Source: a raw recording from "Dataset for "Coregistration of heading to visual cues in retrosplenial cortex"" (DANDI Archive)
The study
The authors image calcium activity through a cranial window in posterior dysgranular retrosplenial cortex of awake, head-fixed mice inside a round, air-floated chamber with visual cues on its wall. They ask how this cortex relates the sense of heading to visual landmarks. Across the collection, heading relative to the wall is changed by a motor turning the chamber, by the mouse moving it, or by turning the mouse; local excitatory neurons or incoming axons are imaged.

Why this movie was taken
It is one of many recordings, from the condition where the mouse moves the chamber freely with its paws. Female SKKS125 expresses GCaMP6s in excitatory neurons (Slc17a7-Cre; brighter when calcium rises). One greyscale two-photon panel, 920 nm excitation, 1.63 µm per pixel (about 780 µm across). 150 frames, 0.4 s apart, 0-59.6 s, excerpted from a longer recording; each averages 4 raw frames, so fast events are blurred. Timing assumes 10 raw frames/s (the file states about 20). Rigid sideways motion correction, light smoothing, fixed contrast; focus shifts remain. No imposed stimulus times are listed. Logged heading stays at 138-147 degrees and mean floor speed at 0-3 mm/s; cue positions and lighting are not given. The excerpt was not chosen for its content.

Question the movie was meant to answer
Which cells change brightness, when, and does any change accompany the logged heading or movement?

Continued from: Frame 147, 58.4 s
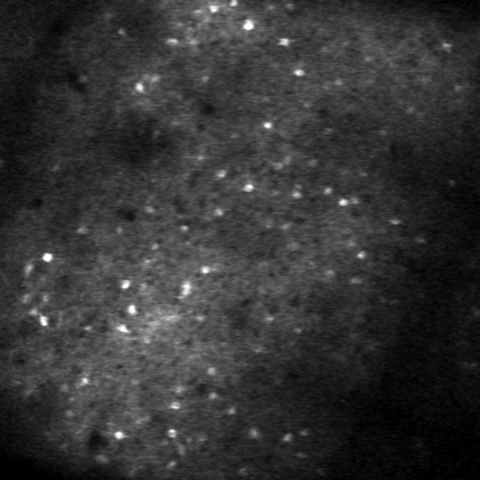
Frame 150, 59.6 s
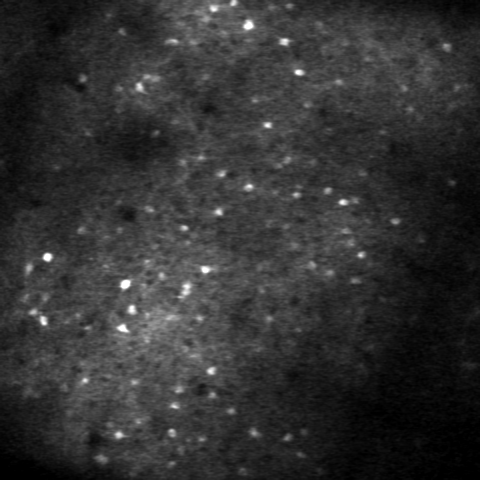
Excitatory neurons keep bursting as the excerpt ends. The strongest rise is below the dense neuropil, where a soma near a dark vessel-like spot climbs at every step from 58.0 s to 59.6 s; the vessel does not change beyond noise, so spikes summing in GCaMP6s are the likely cause. At the neuropil's left edge, the upper neuron brightens by 58.8 s and again by 59.2 s, then holds, and the lower one strengthens more modestly, while the cell between them, which burst near 56 s, holds. Display saturation makes the upper cell look larger. The close pair above the neuropil dims from its 58.4 s peak, and several lower somata weaken.

Across the minute, neurons took turns being active while the whole population grew from few distinct cells to several times as many, dipped near 55 s and recovered. The dark vessels stayed similar, so calcium probably dominated, with slow drift in depth possible. With logged heading almost fixed, this excerpt cannot test heading tuning, and the timing probably reflects ongoing network activity, arousal or small movements. The round cell's clipped centre hid any change, but its rim swelled and shrank, sometimes with its processes, so it probably fired too and may also hold excess indicator.

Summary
Excitatory neurons in this cortex combine visual, heading and local inputs. When they spike, calcium enters and brightens GCaMP6s, which then fades over a second or more, so the movie reports bursts better than single spikes. At 0.0 s only a few dozen somata stood out. Scattered neurons then brightened at staggered times from 2.0 s, and the bright set kept changing. Three near-complete transients, at 24.8-29.6 s near the lower left edge, 34.0-37.6 s beside the dense neuropil and 48.8-52.8 s almost 100 µm from the round cell, most clearly resemble a burst followed by calcium clearance. Other neurons stayed bright for many seconds, probably through repeated bursts or high resting fluorescence. The population also moved as a whole: distinct somata roughly tripled by about 24-26 s, peaked near 40.4 s, fell by a third or more by 55-56 s and partly recovered. Vessels and small dark profiles kept about 90% of their contrast throughout, so the broad gains near 10, 15, 38, 46.8 and 58 s are mostly calcium; a small depth drift, most plausible near 24 s, is not excluded. The round cell was clipped at the display ceiling, but its rim swelled at about 2, 16 and 45.6 s as processes beside it appeared, so it probably fired as well.

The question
The movie answers this partly. It shows which cells change and when: scattered somata, mostly on separate schedules, riding on shared rises and falls. The best examples are the transients above, the right-of-centre neuron rising at 10.4-11.6 s, another there at 41.2-41.6 s, and the stepwise rise at the left edge of the neuropil at 55.6-56.0 s. No change could be tied to the logged heading or movement. The number of distinct somata and the heading both drift upward early (138 to 147 degrees), so they correlate over the minute (r about 0.8), but not step by step or after 24 s (r about 0.2), and the quieting near 55 s came at 145-146 degrees. Mean floor speed stayed at 0-3 mm/s, logged only every 3 s. With nine degrees sampled, the excerpt neither demonstrates nor excludes heading tuning, although the staggered timing argues against one shared heading signal. The timing assumes 10 raw frames/s.

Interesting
1. The distinct population roughly tripled between 0 and about 25 s, then dropped within about 3 s near 54 s. Rising and falling arousal could recruit and release neurons; slow depth drift could expose some. Confidence is high in the change and moderate that activity dominates, because the dark vessels changed little. Pupil and paw video with a vessel marker to track depth, as used to correct z-motion elsewhere (PMC7318612), would separate these.

2. Some neurons turned on and stayed on. One right of centre rose about sevenfold from its early level by 11.6 s and stayed high for the remaining 48 s, and an upper cell was mostly bright from about 18 s. They could fire persistently at the held heading, or follow arousal. Confidence is moderate that the signal persists, low about the cause. Stepping the chamber through all headings, in light and dark, would test this.

3. Close neighbours diverge. In a central pair under 20 µm apart, one fell as the other rose between 24 and 31 s; beside the lower vessel-like spot, the lower cell fired first at 45.6-46.8 s, the upper joined at 47.2-47.6 s, and only the upper rose again after 58 s. They may receive different inputs. Confidence is moderate to high. Longer, depth-corrected recordings could compare pairwise correlation with distance, followed by paired patch recordings or input tracing.

